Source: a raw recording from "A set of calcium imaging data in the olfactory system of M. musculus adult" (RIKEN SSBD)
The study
In vivo two-photon GCaMP imaging of sensory neurons, their terminals in olfactory bulb glomeruli, and mitral/tufted cells, comparing activity during nasal airflow and during odors at several dilutions.

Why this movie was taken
It is one trial of a concentration series (butyric acid and 'Hex' at several dilutions, plus blanks) that lets responses be compared across odor, dilution and no odor. The mouse is alive and tracheotomized, with artificial sniffing, one cycle per 0.6 s (inferred). GCaMP3 (brighter when calcium rises) is in mitral/tufted cells, probably dendrites in glomeruli (inferred). Odor: 'Hex' 1:900, hexanoic acid or hexanal (from the file label). Stimulus times are not recorded; onset near 55 s is inferred from other trials, offset unknown. Both panels show the same 509 x 24 µm strip (0.66 µm per pixel). Top: fluorescence in gray. Bottom: dF/F against the 48-53 s mean; black no change, red to yellow to white increase, blue to cyan decrease. 207 frames, 0.106 s apart, each the mean of 3 scans, cover 48.0-69.8 s of a 73 s recording. Smoothed; no motion or bleaching correction, so shifts can mimic signal.

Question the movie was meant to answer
Does fluorescence along the strip change during the trial, and if so where, when and in which direction?

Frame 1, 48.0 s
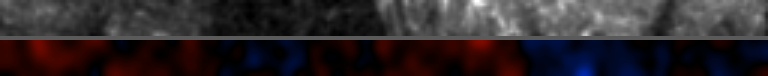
The strip probably crosses several glomeruli of the olfactory bulb, where mitral and tufted cells spread dendritic tufts to collect input from sensory axons. Each glomerulus pools axons from sensory neurons expressing the same odorant receptor, so an odor should drive some glomeruli and not others. Glutamate from those axons depolarizes the tufts, and calcium entry brightens GCaMP3; local interneurons can also inhibit them. Nasal airflow alone can drive this pathway, since some sensory neurons respond to mechanical stimulation, so the artificial sniffing may keep the tufts active before any odor. The trial asks which tufts 'Hex' at 1:900 excites or suppresses beyond that ongoing activity.

The tufts are now in their pre-odor state. Labelled neuropil forms a dim patch about 135 µm long, then a poorly labelled gap of about 110 µm, then a brighter, fibrous stretch divided from a last patch by a narrow dark cleft. These gaps may be periglomerular tissue or vessels. Calcium signal sits slightly above the baseline mean in the dim patch and the near half of the bright stretch, and slightly below it in the far half. This frame belongs to the baseline window, so the differences could be sniff-related activity, noise or slight tissue movement, and not an odor response.

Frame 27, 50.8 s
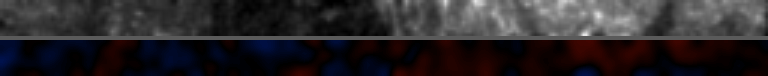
The tufts are still in their pre-odor state, and their calcium already beats with the artificial sniff. Every well-labelled patch rises and falls once per 0.6 s around baseline, with no lasting rise or fall. Near 49 s the near half of the bright stretch also sags for about a second, then returns. Clean airflow probably drives this: in awake mice airflow-evoked firing of sensory neurons feeds basal glomerular activity (PMC13116878), and GCaMP3 can carry a breathing rhythm before odor (PMC4429559).

The beat has its own timing in each patch. The far half of the bright stretch peaks about 0.08 s before the near half, and the last patch about 0.23 s after it, so the last patch is nearly opposite to its neighbour. The same lags appear in the blank and in the other odor trials examined, so they belong to the patches, and the two halves of the bright stretch are probably separate glomeruli, each about 90 µm long. Nearly all of each patch brightens together, in place, and sideways movement at the sniff rate is at most about 0.15 µm. A small rhythmic focus change cannot be excluded. The bright spot at the strip's edge drifts slowly instead, so its change is probably separate from the sniff.

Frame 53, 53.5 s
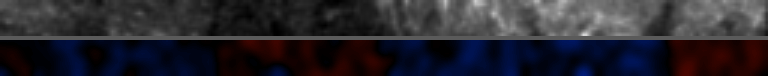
The tufts are still in their pre-odor state and keep beating with the 0.6 s sniff, now on a slowly sagging baseline in the dim patch. Its near half slips below baseline from about 51.7 s and its far half from about 52.2 s; the far half dips with each beat, deepest near 52.4 and 53.1 s, and recovers in between and at 53.3 s. The near half of the bright stretch dips at the same two moments, because its beat is almost in step with the dim patch. Each fast dip is therefore a sniff trough, and the slow sag beneath it could be a brief drop in airflow-driven or spontaneous sensory input, or inhibition by local interneurons. Structures keep their positions, which argues against sideways movement, but a small focus shift remains possible.

The halves of the bright stretch differ at 51.7 and 52.6 s because the far half runs slightly ahead in each cycle, and the last patch keeps beating almost opposite to its neighbours. The dim patch's halves share the beat but sag at different times, so it may span two glomeruli as well. With the odor probably due near 55 s, a response must outlast or exceed these swings.

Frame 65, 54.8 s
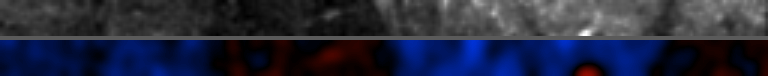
The tufts of the bright stretch now hold calcium below baseline, averaged over each sniff, for longer than in the earlier swings. In the near half the sniff peaks stop reaching baseline from 53.5 s and the decline deepens. The far half still recovers at 53.7 to 53.9 s, then joins it from 54.1 s, and both are at their lowest so far at 54.8 s. The dim patch still beats, its far half up at 53.9 s and down by 54.1 s. The last patch also keeps its full beat, so uniform bleaching is an unlikely cause.

Reduced airflow-driven input, or inhibition by periglomerular interneurons, could lower calcium in these tufts. Two butyric acid trials of the same series first respond at about 55.2 s, so this fall probably starts too early to be odor suppression and may be a spontaneous change in sensory drive or bulb state. A focus shift also remains possible: the small bright spot at the strip's edge goes from below baseline to clearly above it as its surroundings dim, as if a bright process were moving into view, though it could be locally active. No patch shows sustained excitation yet.

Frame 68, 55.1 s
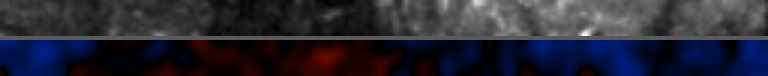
The tufts in the near half of the bright stretch regain calcium, returning almost to baseline within about 0.3 s. This is the rising phase of one sniff beat, though a taller one than the two before it, so it cannot yet show whether the decline since 53.5 s has ended. Renewed airflow-driven input or release from interneuron inhibition could lift this beat. The odor is due around now, so its first input could also contribute, but nothing has risen clearly above baseline.

Recovery is uneven. The far half of the bright stretch stays below baseline, again differing from its neighbour. The dim patch recovers in its far part but not its near end. The last patch slips from around baseline to below it, at the moment when its own beat should reach a trough. A focus shift is still possible, since the bright spot at the strip's edge loses most of its increase as its surroundings partly recover. The poorly labelled gap is modestly raised, mainly around a thin bright process, but its dim baseline makes small changes look large.

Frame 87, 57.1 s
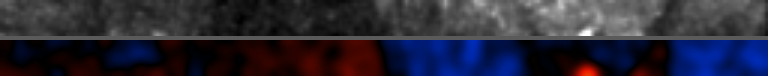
The tufts in the last patch lose calcium and nearly lose their sniff beat, the first clear change after the inferred odor onset. Their expected rise near 55.3 s does not come; calcium slides to a steady low level by 56 s, and the 0.6 s swing almost vanishes. This begins within about 0.2 s of the time when butyric acid trials of the series first respond, and the blank trial keeps its beat here, so 'Hex' is the likeliest cause. The near half of the bright stretch returns to baseline at 55.2 and 55.7 s, then stays low from 56.0 s with its beat roughly halved.

The odor could be reducing airflow-driven input or recruiting interneurons that inhibit these tufts. In other imaging, suppressed mitral/tufted calcium nearly always came with less glutamate input (PMC8059884), which favours reduced drive. A focus drift would have to cancel the beat in some patches alone.

The far half stays low until about 56 s, then returns close to baseline by 56.8 s. The bright process at its edge rises abruptly from 56.4 s and stays raised, through local calcium entry or by moving into view. The dim patch keeps its normal beat, with peaks near 55.7, 56.4 and 57.0 s, so the sniff itself continues.

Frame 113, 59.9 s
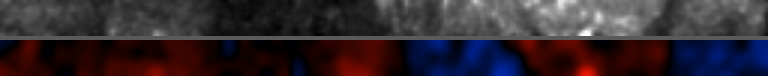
The tufts in the near half of the bright stretch and in the last patch keep their calcium below baseline throughout. The near half has now been low for about 4 s and the last patch for nearly 5 s, both longer than any pre-odor swing, and their sniff beats stay weak: the last patch's is about a third of its earlier size or less, the near half's under half. The blank trial shows neither loss, and the other 'Hex' trial examined, at 1:8100, shows both, so suppression by the odor is now the best reading. Reduced sensory drive is a likely cause, but inhibition between glomeruli is also used to explain suppressed mitral/tufted responses (PMC11908152).

The far half, lying between them, stays around baseline until 58.9 s, then rises weakly across most of its width from 59.2 s, still in sniff beats. Opposite changes in neighbours fit separate glomeruli with different input, and argue against uniform bleaching. Slow focus drift remains possible, because the bright process stays raised and the low zone shrinks slightly at the gap edge.

The dim patch beats at its usual size, peaking every 0.6 s from 57.5 s, on a baseline only slightly raised. Its smaller shifts are no larger than the blank trial's drift, so it shows no clear sustained response.

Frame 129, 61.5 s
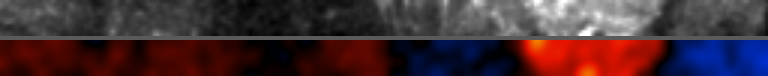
The tufts in the far half of the bright stretch suddenly fire up together, the strongest excitation so far. Their calcium is faintly raised through 61.2 s in small sniff beats, with no ramp, then jumps well above every earlier swing by 61.5 s. The rise fills the patch and stops at the cleft and at the near half, strongly supporting a single glomerulus about 90 µm across. Its structures brighten in place, so a focus shift is an unlikely cause.

The jump comes over 6 s after odor onset. In two butyric acid trials of the series, responses begin to fail from about 61.4 s, so the odor probably ends around now. The 'Hex' 1:8100 trial jumps in the same patch at about the same time, and the blank does not. These tufts are therefore probably giving an off or rebound response to the end of the odor; cells around glomeruli can be excited at odor offset (PMC3578271). Shared sensory input could recruit them together.

The last patch stays below baseline, while the near half partly recovers from 61.0 s, before the jump. The dim patch dips at 60.3 s and then gives its largest beat so far at 61.1 to 61.2 s, in both halves, so it begins to rise slightly before the far half.

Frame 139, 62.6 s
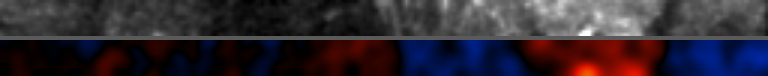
The tufts in the far half of the bright stretch stay excited, and their calcium pulses with the sniff. It is high through 61.8 s, falls by 61.9 to 62.1 s, rises again at 62.3 to 62.4 s and fades by 62.6 s, remaining strongest beside the bright process at the strip's edge. The second surge makes a single all-or-none burst less likely than repeated input.

The dim patch surges at 61.8 and again at 62.3 s, mainly in its far half, and returns near baseline after each. The near half's decrease also eases and deepens in step. This is the same 0.6 s beat the patches carried before the odor, now riding on excitation, so airflow probably keeps pacing tufts whose drive has changed. The falls are quick, but a decay constant of about 150 ms is reported for GCaMP3 from high calcium (PMC4429559), so they do not require tissue movement. Rhythmic focus change may still add a little.

The last patch stays below baseline and its beat remains nearly absent, consistent with persistent inhibition or reduced input.

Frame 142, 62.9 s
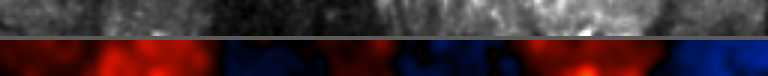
The tufts in the dim patch's far half fire up again, their fourth surge in under 2 s. Their calcium climbs from near baseline at 62.6 s, through a weak rise at 62.7 s, to a strong increase by 62.9 s. With earlier surges at 61.1, 61.8 and 62.3 s, they follow the 0.6 s sniff beat that ran through the baseline, but each now reaches two to three times its pre-odor height. Repeated sniff-paced input to more excitable or more strongly driven tufts explains this better than a single burst.

The rise fills a zone about 75 µm long, ending sharply at the poorly labelled gap and at the near half, which rises only weakly. This strengthens the idea that the dim patch spans two glomeruli; 75 µm is close to the median effective diameter of mouse glomeruli, about 78 µm (PMC12686850). Small structures brighten in place, favouring calcium entry over sideways movement, though rhythmic focus shifts remain possible.

The far half of the bright stretch stays moderately excited with little new surge, so the two glomeruli are not equally modulated. The near half eases toward baseline; the last patch stays low.

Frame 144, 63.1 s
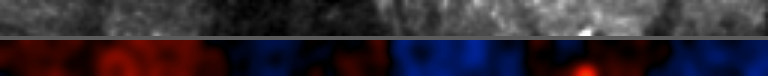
The tufts now lose calcium together in three glomeruli, as in the falling phase of the earlier pulses. In the dim patch's far half, the latest surge is already weaker at 63.0 s and only moderate by 63.1 s. The far half of the bright stretch slides from moderately raised to near baseline, about 1.6 s after its first jump, and the near half drops from just under baseline to clearly below it.

A shared pause in airflow-driven input between sniffs would explain such a joint fall, with the near half's drop riding on its lasting decrease. The last patch stays low without deepening, easing slightly, and the dim patch's near half stays weakly raised, so brightness is not falling everywhere. Structures dim in place, so sideways movement is unlikely, though a small rhythmic focus change may contribute.

The bright process at the strip's edge stays strongly raised while the tufts around it fade, so its signal is at least partly separate: local calcium entry or a lasting focus change.

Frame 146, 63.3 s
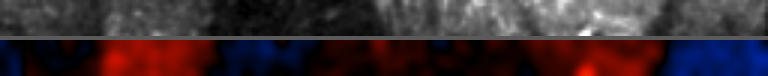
The tufts of the same three glomeruli regain calcium together, starting another pulse. The dim patch's far half is still moderately raised at 63.2 s, then climbs strongly by 63.3 s, about 0.4 s after its last peak and still rising. The far half of the bright stretch climbs from near baseline to clearly raised. The near half rises from well below baseline to around or faintly above it, briefly cancelling its lasting decrease. The pulse keeps to the 0.6 s sniff beat, so airflow-paced input is probably strong enough here to offset the near half's suppression, or the suppression is lifting.

The dim patch's near half instead falls to baseline or just below as its neighbour surges. Its beat normally runs only about 0.05 s later, so timing explains part of this, but the difference in height supports two glomeruli. The last patch stays low. These opposite behaviours rule out a strip-wide brightness change. Fibres at the gap edge change slightly in appearance, so a small focus change could still contribute.

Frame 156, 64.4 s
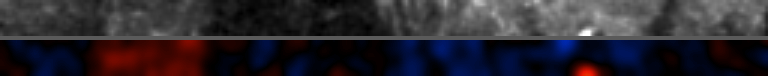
The tufts in the near half of the bright stretch and in the last patch come out of their long decreases almost together. The near half's beats reach above baseline from 63.4 s. The last patch rises to baseline at 63.7 s, dips once more, then passes slightly above it at 64.3 s as its own 0.6 s beat returns. The odor probably ended about 2 s earlier, so inhibition may be wearing off or normal airflow-driven input returning as residual odor clears.

The dim patch's far half keeps firing in rhythm. Its pulse peaks near 63.6 s, calcium falls by 63.9 s, surges at 64.1 s and fades by 64.4 s. Six pulses since 61.1 s average 0.6 s apart, strong support for sniff-paced input. Even the latest troughs stay above baseline, probably because input persists or calcium does not fully clear between cycles. A small process at the edge brightens and dims in place with each pulse, though rhythmic focus movement could do the same.

The far half of the bright stretch instead loses its excitation, fading to below baseline by 64.4 s, about 3 s after its jump; only the bright process stays raised.

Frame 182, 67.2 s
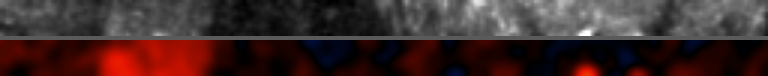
The tufts in the dim patch's far half keep their calcium above baseline throughout, so this glomerulus has now been largely excited for over 5 s, the most lasting increase of the trial. Five sniff-paced pulses peak near 64.7, 65.2, 65.9, 66.5 and 67.1 s, almost exactly 0.6 s apart, and calcium stays raised in the troughs between them. Repeated airflow-driven input, with some lasting depolarization beneath it, probably sustains this. The odor probably ended near 61.4 s, so this looks more like an after-response than a direct odor response. The near half shares the beat but repeatedly returns to or below baseline, further supporting two glomeruli.

The far half of the bright stretch also beats, with its tallest pulse here at 65.8 s, and drops below baseline by 66.2 s, so its excitation has become ordinary sniff beats. The near half dips slightly later in the same cycles. The last patch has regained a full beat around baseline, almost opposite to the far half, as in the baseline period, so its suppression is over.

Several edge processes brighten when neighbouring tufts do, and one appears near the cleft at 67.2 s, so slight tissue movement may still contribute.

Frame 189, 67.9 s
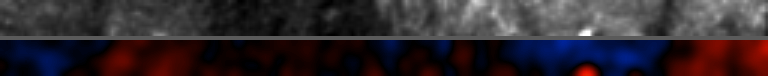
The tufts in the dim patch's far half go through another full pulse: calcium falls to weakly raised by 67.4 to 67.5 s, surges by 67.7 s and fades again by 67.9 s. The 0.6 s sniff beat persists, probably driven by airflow, on excitation that still outlasts each trough, though this peak is lower than the one before.

The dim patch's near half and the near half of the bright stretch dip and recover in step with it, from a lower level. The two halves of the dim patch therefore share the rhythm but only one holds lasting excitation, a better argument for two glomeruli than opposite swings.

The bright stretch's far half drops below baseline at 67.3 and again from 67.8 s, just as the last patch rises, clearly so by 67.9 s. The last patch trailed the far half by about half a sniff cycle before the odor too, and does so in the blank trial, so this opposition is a standing difference in sniff-phase timing and needs no inhibition started by the odor. Airflow reaching different receptors at different times, or steady lateral inhibition, could set it; a rhythmic focus change could also contribute.

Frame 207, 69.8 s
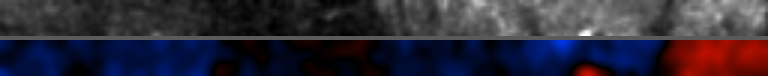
The tufts in the dim patch's far half lose their lasting excitation: calcium still peaks near 68.3, 68.9 and 69.5 s, but the troughs reach or pass just below baseline near 68.6 and 69.2 s, and calcium is clearly below it by 69.8 s. The after-response is probably waning after about 7 s, while sniff-paced drive continues. The near half of the bright stretch follows the same beat and ends low. The far half falls at 68.6 and 69.2 s, recovers little at 69.5 s and is low again at 69.8 s.

The last patch keeps its nearly opposite beat, up at 68.5 and 69.1 s, then strongest of the trial at 69.8 s as the other glomeruli dip. The usual phase difference explains the opposition; the extra height could be rebound, slow recovery or a slight focus change, and the recording shown ends before it can be followed.

The trial therefore shows suppression in two glomeruli during the inferred odor period, excitation mainly after it in two others, and a sniff rhythm that was present from the start. The blank trial shares the rhythm but not the strong decreases or the jump, so these are probably effects of 'Hex', though stimulus times were not recorded.

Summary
Mitral and tufted cell tufts collect sensory-axon input within glomeruli, and local interneurons can inhibit them. Calcium entry, reported by GCaMP3, therefore reflects each glomerulus's balance of airflow or odor drive and inhibition.

From the first seconds every labelled patch beat once per 0.6 s sniff, each with its own phase. The near half of the bright stretch sagged from 53.5 s, recovered at 55.2 s, and stayed low from 56.0 to about 61 s, clearing fully by 63.4 s. The last patch was low from about 55 to 63.6 s and nearly lost its beat. The bright stretch's far half jumped at 61.5 s, pulsed, and had faded by 64.4 s. The dim patch's far half began larger sniff-paced surges at 61.1 s and stayed largely excited until about 68 s.

Butyric acid trials of the series place odor onset near 55.2 s and its end near 61.4 s. The decreases therefore mostly fall during the odor, and the strong excitation follows it. Reduced sensory drive or interneuron inhibition probably caused the decreases; off or rebound excitation probably followed. A small focus change may contribute.

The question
The movie answers this well. Fluorescence changes by patch and in both directions. Decreases are clearest in the bright stretch's near half (56 to 61 s) and the last patch (55 to 63.6 s). Increases are clearest in the bright stretch's far half (61.5 to 63.6 s), the dim patch's far half (61.1 to about 68 s) and, briefly, the last patch (69.8 s). The faster swings are sniff beats present before the odor.

Attribution to 'Hex' is probable, not certain. The blank trial shows the beat without the decreases or the jump, though its dim far half also rises mildly at 58 to 64 s; the 1:8100 'Hex' trial repeats both decreases and the jump. The near half's first sag precedes the odor, stimulus times were inferred, and only one blank was compared.

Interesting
1. During the inferred odor the last patch lost its sniff beat as well as its mean signal, while the dim patch kept beating normally. Focus drift or a weaker sniff would not easily do this to some patches alone. 'Hex' may reduce airflow-driven firing in some sensory axons, or inhibit their target tufts. Confidence in suppression is moderate to high, in its cause low. Imaging glutamate release with calcium in the same glomeruli would separate these.

2. The bright stretch's far half jumped near the inferred odor offset, and did so at 1:8100 too. This could be rebound from inhibition, or an input unmasked as odor clears. Confidence in an off response is moderate. Varying odor duration with recorded valve times would test whether the jump moves with offset.

3. Glomeruli beat at fixed different phases without odor: the bright stretch's far half about 0.08 s ahead of its near half, the last patch about 0.23 s behind it, in the blank too. Airflow timing or local inhibition could set this. Confidence in the phases is high, in their cause low. Imaging sensory terminals while recording airflow, and an inert label to measure movement, would test it.

